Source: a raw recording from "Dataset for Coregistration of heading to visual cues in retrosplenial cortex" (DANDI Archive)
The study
The authors image calcium activity in the retrosplenial cortex of awake, head-fixed mice while a motor turns an air-floated circular chamber with wall cues around them. The mouse walks with the floor, so its heading relative to the cues changes while its head stays still. Local neurons, or axons from the anterodorsal thalamus or higher visual areas, are recorded to ask how this region relates heading to visual landmarks.

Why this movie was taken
It is one of many recordings, not chosen for its content. Female mouse SKKS093; identical cues on opposite walls; lights on or off not recorded. Two-photon imaging (920 nm) through a cranial window of anterodorsal thalamic axons and boutons, virally labelled with GCaMP (6s in the file, 7b in the paper), brighter when an axon is active. One greyscale panel, 1.09 µm per pixel, about 414 µm wide. 180 frames, 0 to 53.7 s, 0.3 s apart, each averaging 3 raw frames, binned 2x2 and lightly smoothed; fixed contrast, no motion or bleaching correction. It is an excerpt of a longer recording. Chamber still 0 to 3.8 s, then turning at about 20 degrees/s to the end; back at the starting heading at 22.6 and 40.7 s.

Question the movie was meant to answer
Does fluorescence of the axons and boutons change while the chamber is still or turning, where, and is any change related to heading?

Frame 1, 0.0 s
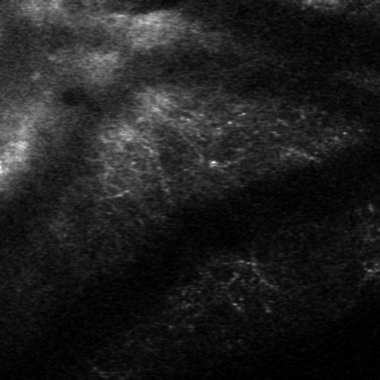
The anterodorsal thalamus sends its axons into retrosplenial cortex, where many of them carry a compass signal. In other recordings, each head-direction neuron there fires most when the animal faces one particular way, and vestibular, motor and visual landmark inputs keep that signal aligned. When spikes reach the boutons, calcium enters through voltage-gated channels, triggers glutamate release and brightens GCaMP. The indicator outlasts the spikes, so fluorescence should trail a heading change.

Here the axons run as thin, branching threads studded with bright beads, probably boutons, in the central patch and a sparser arbor beyond the broad dark band. That band and the other dark lanes are probably surface vessels, which hold no GCaMP and whose blood shadows the tissue beneath. The diffuse glow elsewhere is probably out-of-focus, densely labelled axons, so single fibres cannot be resolved there.

The chamber is still, so the mouse holds one heading relative to the cues. Some boutons and segments already stand out, including one very bright spot in the central patch, but one frame cannot separate firing from strong expression or good focus. Rotation will sweep the heading: tuned axons should brighten at a preferred direction and do so again on later turns. With identical cues on opposite walls, landmarks alone cannot distinguish headings 180 degrees apart.

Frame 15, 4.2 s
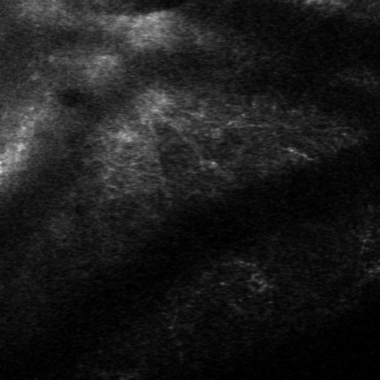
Some axons probably fired a brief burst while the mouse still held one heading, so this activity cannot reflect rotation. By 1.5 s, a short axon segment at the edge of the central patch and a streak in the dense zone beside the vessel shadow had brightened together. Both lost half their extra brightness in about a second, a decay that fits calcium being cleared and released from GCaMP. They could be branches of one axon or co-active axons. Arousal or a small movement could drive such a burst, but neither was recorded here.

The whole field is also fading: mean fluorescence falls by about 12% from 0 to 3.6 s, in the diffuse glow as well as in boutons, including the very bright spot. Blur should move light within the field more than remove it, so thalamic input as a whole has probably quietened while the chamber stands still. Brain motion adds to this, because from about 3 s the sparser arbor exchanges its threads for a small loop, which suggests the focal plane shifted.

Rotation began only 0.3 s ago, about 5 degrees of turn, too little to reveal tuning.

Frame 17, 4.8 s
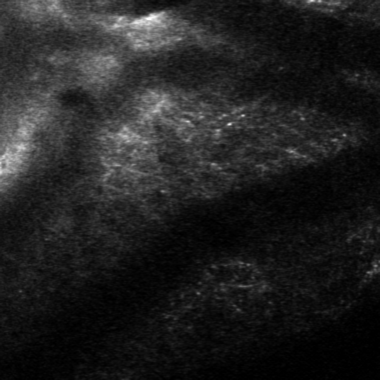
The thalamic input is switching up as rotation starts: fluorescence is rising in the central patch, the dense zone and the sparser arbor together, and by 4.8 s the field is about a quarter brighter than just before the turn. Many axons are probably firing more at once. Thalamic head-direction cells elsewhere fire faster when the head turns faster (PMC9770022), and arousal or stepping could also contribute.

The brain is probably moving under the objective too, as the mouse adjusts to the moving floor. By 4.5 s the small loop in the sparser arbor has given way to a thin thread, and by 4.8 s threads and beads there are sharper. In the central patch, the smooth fibres curving around a dark gap fade as beaded boutons emerge, a few of them very bright, and the fibre at the patch's far end breaks up and dims. The ranking of bouton brightness is reshuffled in both arbors at once. Calcium entry can brighten an axon but cannot change its path, so a focal shift accompanies the activity.

The heading has changed only about 16 degrees, and focus and onset of turning coincide, so tuning cannot be read yet.

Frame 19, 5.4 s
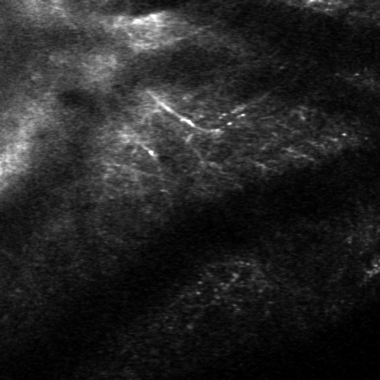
A long axon segment, about 90 µm, has either fired or entered the focal plane, and the tissue gives reasons for both. Only one short stretch on its path was bright at 4.8 and 5.1 s; by 5.4 s a nearly continuous, smooth process stands out, and a second, shorter segment with a swelling has appeared nearby. A spike crosses this distance in milliseconds, so a burst should fill the whole in-focus length with calcium within one frame. The bright boutons just beyond its end kept their place and much of their brightness, which fits selective firing.

The pair rises with the rest of the field, now about 30% brighter than while the chamber was still, so it may be part of a general increase in activity at the start of turning. Yet fine branches have also appeared around the dark gap, while the sparser arbor has exchanged its curved thread for scattered beads. The brain is therefore probably still shifting in depth, and an obliquely running axon could be revealed piece by piece.

The heading has turned about 28 degrees. If this is tuned firing, the same axon should brighten again near 24 and 42 s.

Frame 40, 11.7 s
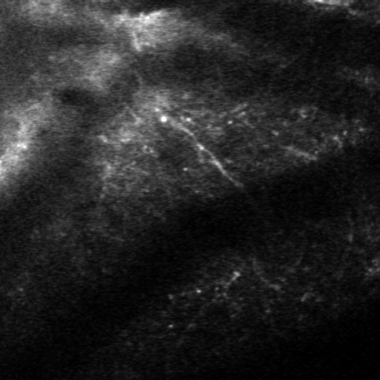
Several axons in different places have probably fired in the first half of this turn, on top of a field that has stayed about a third brighter than at rest. The long segment and its shorter neighbour peaked together at 6.0 s, dipped near 8.7 s, surged again from 9.0 s and were lost by 11.7 s. Their matched rise and fall suggests shared spiking, as in branches of one neuron, but two surges about 70 degrees of heading apart are not what one narrow preferred direction predicts.

Two more processes lit up. A beaded axon about 90 µm long stood out in the sparser arbor from 6.0 s, strongest near 6.6 s, and faded slowly. A branched process appeared in the dense zone across the vessel shadow by 8.1 to 8.4 s, peaked at 9.0 s and was fading by 10 s. Boutons elsewhere hardly changed their relative brightness meanwhile, so calcium entry fits better than defocus.

Boutons lining the vessel shadow at the patch's far end brightened from 7.5 to about 11.4 s, roughly 70 to 145 degrees into the turn. If heading drives them, they should brighten again near 26 to 30 s.

By 11.7 s a differently routed fibre, about 110 µm long and ending at a very bright bead, occupies the patch; several boutons changed around 11.4 s, so some depth shift may help reveal it.

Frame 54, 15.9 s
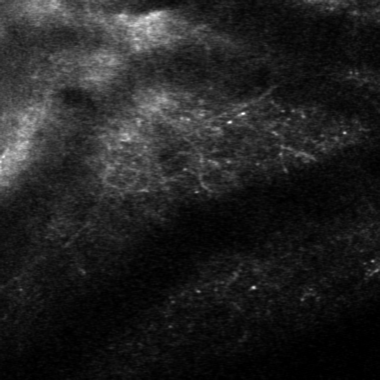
An axonal burst is fading in the central patch. The 110 µm fibre and its terminal bead weakened together by 12.3 s and were nearly lost by 13.2 s, losing half their extra brightness in about 1.2 s. Several nearby boutons, including a pair close to the bead, stayed visible in place, which fits calcium clearing from one axon better than wholesale defocus, though a thin fibre could still slip out of focus sooner than its neighbours.

From 14.4 s, fine curved threads and a branched fibre at the patch's far end emerged while the sparser arbor lost detail. Most boutons in the patch kept their brightness through this, so individual fibres firing explains it about as well as a depth shift.

Two boutons in mid-patch were somewhat brighter at 15.3 to 15.9 s, about 215 to 230 degrees into the turn. They probably belong to one active axon, since a fibre leading beyond them appeared at 15.9 s. But they have been bright ever since turning began and gained only about a fifth, so this is weak evidence of a preferred heading. If heading drives them, they should strengthen again near 34 s.

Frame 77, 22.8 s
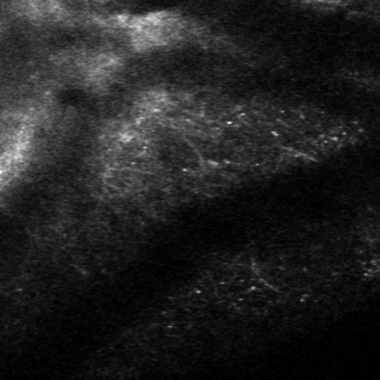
The chamber has completed its first full turn, and the thalamic axons show mixed activity and tissue movement but no clear tuning yet. The brain slid sideways by up to about 2.7 µm between 16.8 and 17.4 s, then beads and threads blurred briefly at 18.3 s and were sharp again by 18.9 s, as expected when the mouse moves against its head fixation.

The mid-patch pair weakens my earlier heading reading: both boutons remained visible in place and were strongest at 18.3 to 20.4 s, about 280 to 320 degrees into the turn. Broad or sustained firing or strong expression fits better than one narrow response near 230 degrees.

Boutons at the patch's far end remained visible but stayed well below their brightness at 7.5 to 9.6 s, so their predicted return near 26 s is still a fair test.

By 22.8 s a curved fibre of about 45 µm appeared in the sparser arbor, on the path of one visible at 9 to 12 s, while nearby boutons held position. An axonal burst is likely, though a small depth shift could also reveal it. The dense zone's glow barely changed over this interval but remains about a third above its level while the chamber stood still, which suggests raised activity pooled over many axons.

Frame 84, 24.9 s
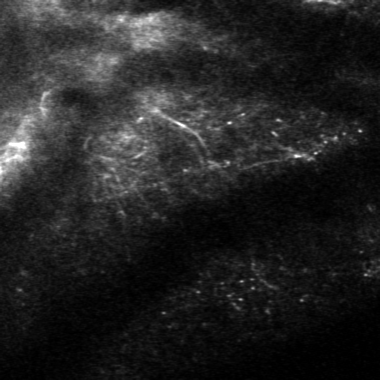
A smooth axon segment, about 80 µm long, is probably firing in the central patch. It emerges at 24.3 s and strengthens over the next two frames, while mid-patch boutons beside it stay in place and the fainter curved fibre alongside persists. Calcium building up along one axon during a spike burst would look like this.

The timing is near the predicted return, roughly 35 to 48 degrees into the second turn, but this is not the long segment: it bends away on its own path, and the long segment itself stays dark. The prediction for that segment therefore fails so far.

The boutons lining the patch's far end are brightening from about 24.6 s, by more than a third as a group, along with a fibre leading to them. Several of the same boutons brightened at 7.5 to 9.6 s, so this looks like a partial return, somewhat earlier in heading.

Streaks in the dense zone strengthen from about 24 s, and a curved fibre beside the vessel shadow follows at 24.6 s, as new curved threads appear at the patch's near end. Most boutons keep their brightness, so co-active axons are likely, with some brain motion still possible.

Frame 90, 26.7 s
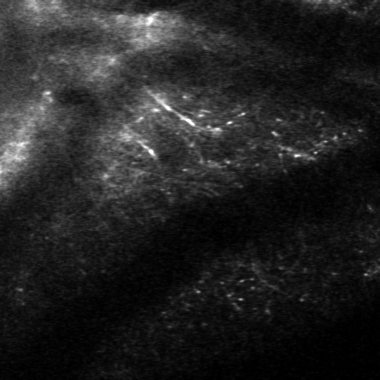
Two axon segments have fired together again, just after a different axon fell silent. The 80 µm curved fibre fades by 25.5 to 25.8 s; then from 26.4 s a straighter segment emerges on another path, with a shorter one bearing a swelling beside it. Both are much brighter at 26.7 s.

This pair, about 90 µm and 30 µm long, follows the same paths as the 5.4 s pair, so it is very probably the same structures, brightening together once more. That supports shared spikes, as in branches of one neuron. It comes on near 80 degrees, within the span it covered on the first turn (about 28 to 115 degrees) but much later than its first onset, so the heading match is loose.

Boutons across the central patch changed their relative brightness around 26.4 s while those in the sparser arbor did not, so a local depth shift may have helped the pair into view. The fibre beside the vessel shadow shortened to a spot. The far-end boutons stay brighter than at 20 to 24 s, overlapping the return predicted from the first turn.

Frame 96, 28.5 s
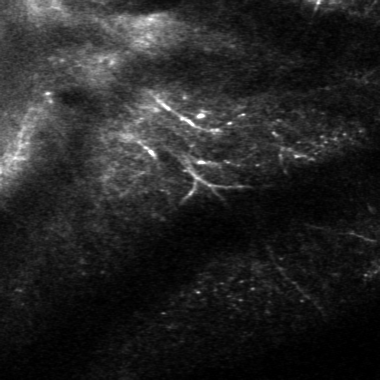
A branched process has probably fired at the patch's edge, beside the vessel shadow. It is faint or absent through 27.6 s, plain by 27.9 s with several branches, strongest near 28.2 s and still bright at 28.5 s. Two bouton-like spots in mid-patch, a thread of roughly 95 µm crossing the sparser arbor and a fibre nearer the far edge brighten with it. The thread lies roughly in line with one of the branches across the vessel shadow, so the two may be one process. Meanwhile the earlier pair and nearly all boutons hold position and brightness, so synchronous calcium entry fits better than defocus.

The smooth, tapering branches look more like a dendrite than a beaded axon. A labelled retrosplenial neuron is possible, but that is a guess; shared arousal or movement could also recruit several cells.

The pair stayed strong to about 27.6 s, then began to fade, which favours firing over a passing focal shift. The far-end boutons are still raised above their level at 20 to 24 s, so their heading reading survives, though they came on earlier than predicted. The new group appeared about 105 to 115 degrees into this turn; heading tuning predicts a return near 46 s.

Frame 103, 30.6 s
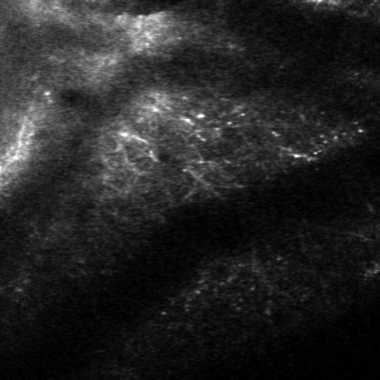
Calcium is clearing from the long segment and the branched process. Both fade gradually from 28.5 to 30.6 s, losing half their brightness in about 1.5 to 2 s, as the brightest mid-patch bouton holds position, a time course that fits slow GCaMP decay. Most other boutons keep their places, so any focal drift is small, although the thread in the sparser arbor is nearly lost by 29.1 s and the thick stem gives way to thinner crossing fibres.

The shorter segment's original stretch fades with its longer partner, which keeps shared spiking likely. But new length appears beyond it: it extends along a curve by 29.4 s, and finer branches stand out from its far end by 30.0 s. A spike would fill one process within a frame, so the added length is either another branch firing separately or an oblique fibre entering focus.

The far-end boutons remain raised, now for about 6 s and across roughly 40 to 160 degrees of this turn. That overlaps the 70 to 145 degrees at which they brightened on the first turn, so heading could contribute, but so broad a plateau could also follow a slow change in activity or focus.

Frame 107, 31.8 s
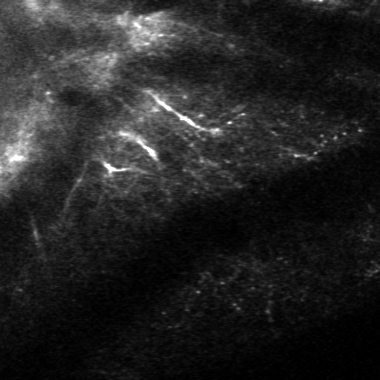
Three smooth processes have probably fired together. From 31.2 s, the long segment of about 95 µm, its shorter neighbour and a Y-shaped piece nearer the vessel shadow brighten sharply, then stay bright. An abrupt rise along most of a process fits a burst loading calcium into GCaMP. The first two retrace the paths they showed at 5.4 and 26.7 s and rise in step again, so they are probably branches of one neuron or tightly coupled; the Y-shaped piece is new.

Depth may have changed as well, mainly in the sparser arbor, where threads and boutons are exchanged. In the central patch the fine branches around the gap and the crossing fibres fade, the brightest mid-patch bouton dims and two faint fibres emerge toward the vessel shadow, but most boutons keep their relative brightness. A focal shift there is therefore too small to explain the surge by itself.

The surge comes about 170 to 185 degrees into this turn, roughly 95 degrees from the pair's onset at 26.7 s and outside the headings it covered on the first turn, which argues against narrow tuning. The far-end boutons stay raised to about 31.5 s.

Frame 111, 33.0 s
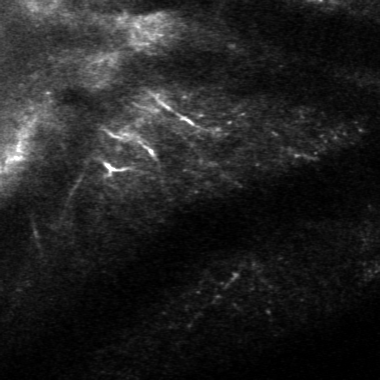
A second group has now fired while the first begins to clear. A short limb beside the shorter neighbour is hinted at by 32.1 s, plain by 32.4 s and strongest near 32.7 s. It is the same axon segment that burst at 1.5 s, on the same path, and the streak in the dense zone brightens with it again. Both rise in about 0.6 s and lose half in about 0.9 s. Two joint bursts suggest branches of one neuron or a shared drive. The first came with the chamber still at the starting heading and this one about 190 to 210 degrees away, so one narrow preferred direction does not explain them.

The long segment thins and dims from 32.4 s without changing course, which fits GCaMP decay after a burst, while the Y-shaped piece stays bright and probably kept firing. This weakens my suggestion that all three are co-active.

The far-end boutons dim and, by 33.0 s, a beaded diagonal axon emerges in the sparser arbor on the path it showed at 6 to 9 s. Some boutons there changed just before, so focus may contribute.

The heading is now about 205 degrees into this turn.

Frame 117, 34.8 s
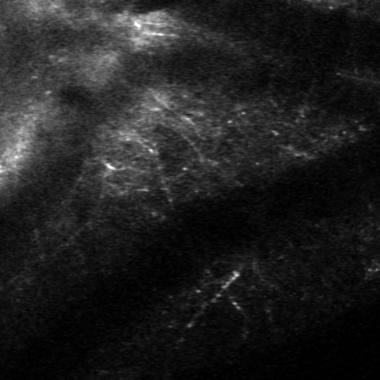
A beaded axon in the sparser arbor has fired, while the smooth processes in the central patch are losing calcium. About 90 µm of the axon brightens along an unchanged path from 33.6 s, standing out most at 34.2 to 34.8 s, while boutons around it keep their places and relative brightness. A second beaded branch becomes plain by 34.2 to 34.5 s, so they could be branches of one axon. This is the axon that stood out more weakly from 6.0 s, roughly 40 to 100 degrees into the first turn; it now fires at about 220 to 240 degrees, which is hard to reconcile with one preferred direction.

The long segment, its neighbour and the Y-shaped piece fade gradually, as GCaMP decay would predict, and the whole field's glow is sinking with them. Fine branches and a curved fibre around the dark gap return and the faint fibres by the vessel shadow fade, so a small depth shift may be added.

The mid-patch pair has dimmed by about 40% since 31 s, just when a heading response was due, which counts further against that reading. If the beaded axon is tuned to its present heading, it should return near 52 to 53 s.

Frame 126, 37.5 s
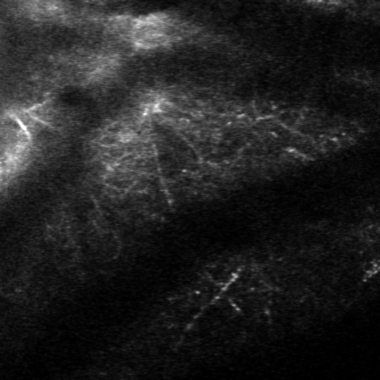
A branched process in the dense zone, across the vessel shadow from the central patch, has fired. Absent at 36.0 s, it shows several limbs by 36.6 s, then strengthens along the same paths to 37.2 s and stays bright, as GCaMP would during a burst. Boutons in both arbors keep their places and brightness, so focus is an unlikely cause. Its smooth limbs again look more like a dendrite than a beaded thalamic axon, though this is a guess. By 37.2 s a second bright cluster joins it at the top of the dark gap, so the two may be co-active.

The same process was bright at 8.4 to 9.9 s, limb for limb. It fired then at about 85 to 115 degrees into the turn and now at about 280 to 300, nearly the opposite way. Opposite walls carry identical cues, so the two headings offer a similar view, and a landmark-driven response could recur like this. But it was not seen at either heading near 18 or 27 s, so two bursts by chance remain as likely.

The beaded axon in the sparser arbor stays bright from about 220 to 295 degrees, as it was during the first of these bursts too. The whole field's glow reached a low near 35.4 s, less than a tenth above its level at rest.

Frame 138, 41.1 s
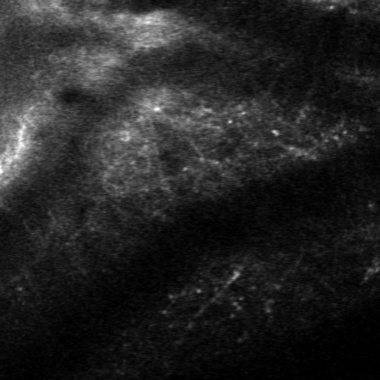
The branched process in the dense zone is losing calcium. Its side limbs and thick stem fade from 38.1 to 39.9 s, losing half their brightness in about 1.8 s, as GCaMP would after a burst. By 40.5 to 41.1 s a bright streak continues below the fading stub. Boutons elsewhere hold steady, so this is more likely another process or branch firing than a general drift in focus.

The cluster at the top of the dark gap resolves into one bright bouton by 39.3 s and persists, so it no longer tracks the branched process; this weakens the idea that the two are co-active. The mid-patch pair, dim since about 34 s, roughly doubles in brightness at 41.1 s, just past the starting heading, and another bouton nearer the far end stands out with it.

The beaded axon dims and loses its side branch's continuity by 41.1 s. A long bright spell need not exclude tuning: thalamic head-direction cells elsewhere fire over roughly 90 degrees, and slow GCaMP decay extends that. But its earlier spell lay at about 40 to 100 degrees, so a return near 52 to 53 s would have to outweigh that mismatch.

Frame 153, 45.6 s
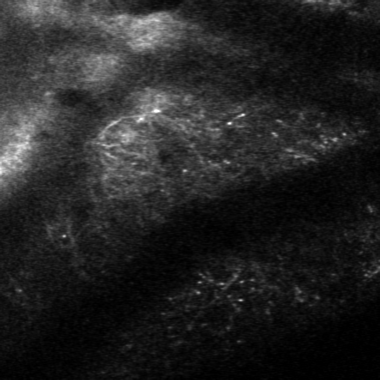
An arched, branching process at the near edge of the patch, beside the vessel shadow, has probably fired. It is plain at 45.6 s, about 95 to 100 degrees into the third turn. The dark-gap bouton and mid-patch pair hold position and most boutons keep their brightness, so calcium entry fits better than a large focal jump.

This is not the branched process of 28.5 s, which lay about 100 µm away on the other side of the dark gap and stays dark as its heading comes round again. The closeness in heading is therefore between two different structures and is no repeat. The long segment and its neighbour, bright in this part of both earlier turns, also stay dark.

A short stub beside the dark-gap bouton is visible by 43.2 s and a faint arc by 45.0 s, before the branches stand out, while a bright spot among new fibres appears below the patch at 45.6 s. The process may have warmed up gradually or drifted into focus. The sparser arbor's long shaft has meanwhile broken into beads and short branches, and the dense-zone streak faded by 42.0 s.

The mid-patch pair has been bright since about 41 s, so it does not share this onset. The far-end boutons are only slightly raised.

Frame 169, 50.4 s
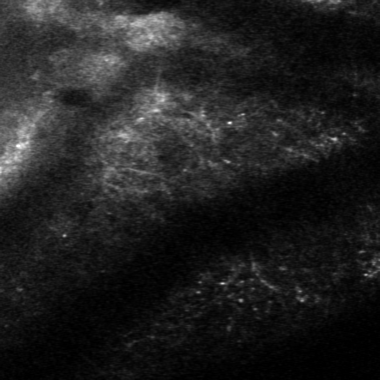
The arched process at the near edge has gone quiet: it is mostly gone by 46.5 s, while the dark-gap boutons stay bright in place. Its brightness halved in about a second, like several other brief bursts in this recording, so calcium clearance is sufficient and a loss of focus need not be invoked. The branched process of 28.5 s, on the other side of the gap, has not returned near 46 s, so its heading prediction fails.

At 48.0 s threads and beads blur in both arbors, then recover within a frame or two, as the brain jumps sideways by little more than a micrometre. A straight fibre in the lower patch, visible at 47.1 s, stands out again on the same path at 50.4 s, about 125 and 190 degrees into this turn, by renewed firing or returning focus rather than one narrow preferred heading.

A thin process running from the dark-gap cluster into the vessel shadow brightens with the cluster by 49.5 s, possibly firing. By 50.4 s a curved fibre of about 45 µm emerges in the sparser arbor, on the same path as at 22.8 s but at a heading almost opposite. The whole field's glow rose to a peak near 48 to 49 s and is falling again.

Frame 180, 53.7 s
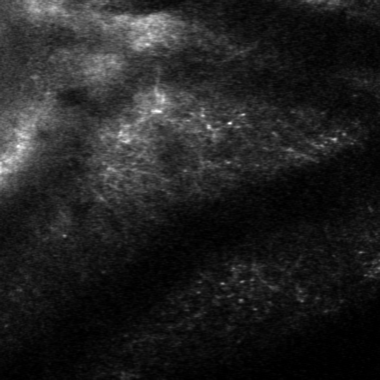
A forked process in the dense zone, across the vessel shadow, has probably passed briefly through focus, perhaps while firing. It emerges at 52.2 s as beads and threads blur in both arbors and the brain jumps sideways by about 1.4 µm, sharpens at 52.5 s, and is nearly gone by 53.7 s. A kinked fibre in the patch appears only around 52.5 s. Appearances during such a jump fit tissue movement at least as well as firing.

The dark-gap cluster and its thin process brighten together by 53.7 s along the path seen earlier. This fits renewed calcium entry, though refocusing could contribute.

The sparser arbor's beaded axon did not return near 52 to 53 s. Blur spoils part of that test, but when beads sharpen afterwards, near 235 to 255 degrees, no continuous axon joins them, which weakens its heading reading further.

Fluorescence changed both at rest and during rotation. The field brightened by about a third when turning began, and individual processes fired in brief bursts, several of them twice or more, but none returned at the same heading on every turn. Thalamic tuning is not excluded: about 2.7 turns, and some movement, cannot settle it.

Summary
Anterodorsal thalamic axons carry heading signals into retrosplenial cortex, where spikes open bouton calcium channels, triggering glutamate release and brightening GCaMP. While the chamber was still, the field dimmed by about 12%, although a short axon segment and a dense-zone streak burst together at 1.5 s. When turning began, fluorescence rose by about a third within 2 s in the patch, sparser arbor and dense zone alike. Single processes then fired for seconds while most boutons kept their places, and several repeated along the same paths: a long segment with a shorter neighbour (5.4 to 10, 26.7 to 29 and 31 to 33 s), the segment and streak of 1.5 s (again at 32.4 s), a beaded axon in the sparser arbor (6 to 11 s, then 33 to about 42 s) and a branched process in the dense zone (8.4 to 9.9 and 36.3 to 39 s). Others appeared once: a 110 µm fibre (11.7 s), a branched process beside the vessel shadow (27.9 to 30 s) and an arched one about 100 µm away (45.6 s). Half-decays of about 1 to 2.5 s fit calcium clearance. The focal plane probably shifted in both arbors at 4.5 to 5.4 s and locally near 26.4 and 31 to 32 s; brief sideways movements or blur came near 17 to 18, 48.0 and 52.2 s.

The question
Partly. Fluorescence changed both at rest and during turning. The clearest change is the field-wide rise at the start of turning, about 33%. It probably reflects raised thalamic activity: three of four other anterodorsal axon recordings from this dataset brightened by 17 to 24% at the same moment, while the fourth and a cell-body recording barely changed. Focus shifted at the same time, so part may be movement. Individual bursts occurred in axons, boutons and branched processes of both arbors and the dense zone. Relation to heading is not established. The processes that repeated did so at different headings: the segment and streak about 200 degrees apart, the dense-zone process near 85 to 115 and then 275 to 330 degrees. The long segment overlapped between the first two turns but was absent on the third. Far-end boutons brightened at 70 to 145 degrees on the first turn and 40 to 170 on the second, but only slightly on the third. The whole field also rose and fell by about 6% once per turn, highest 115 to 160 degrees past the start, but a weaker cycle appears in a cell-body recording. With 2.7 turns, tuning is neither shown nor excluded.

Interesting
1. Smooth, tapering, branching processes flashed beside the vessel shadow (28.2 s) and in the dense zone (9.0 and 37.5 s), and similar ones appear in another recording of this mouse and in one of another mouse. They could be dendrites of retrosplenial neurons: retrosplenial cells project back to the anterodorsal thalamus (PMC12014379), so virus there might label some of them, mixing local activity into a thalamic recording. Confidence is low; apparent width did not separate them from axons. Tracing them through a depth stack, then staining for dendritic and glial markers, would test this.

2. The same sets of processes fired together repeatedly: the long segment and its neighbour in every surge, and the short segment and dense-zone streak at 1.5 and 32.4 s. They may be branches of one neuron, or cells sharing a drive such as arousal. That they brighten together is fairly certain, the cause is not. Tracing the branches and recording pupil and running would separate these.

3. The dense-zone process fired at two nearly opposite headings, which look alike because opposite walls carry the same cues. It might follow landmarks rather than the compass, but it was silent at other passes through those headings, so confidence is low. Many more turns, in light and dark and with a calcium-independent reference fluorophore, would test it.

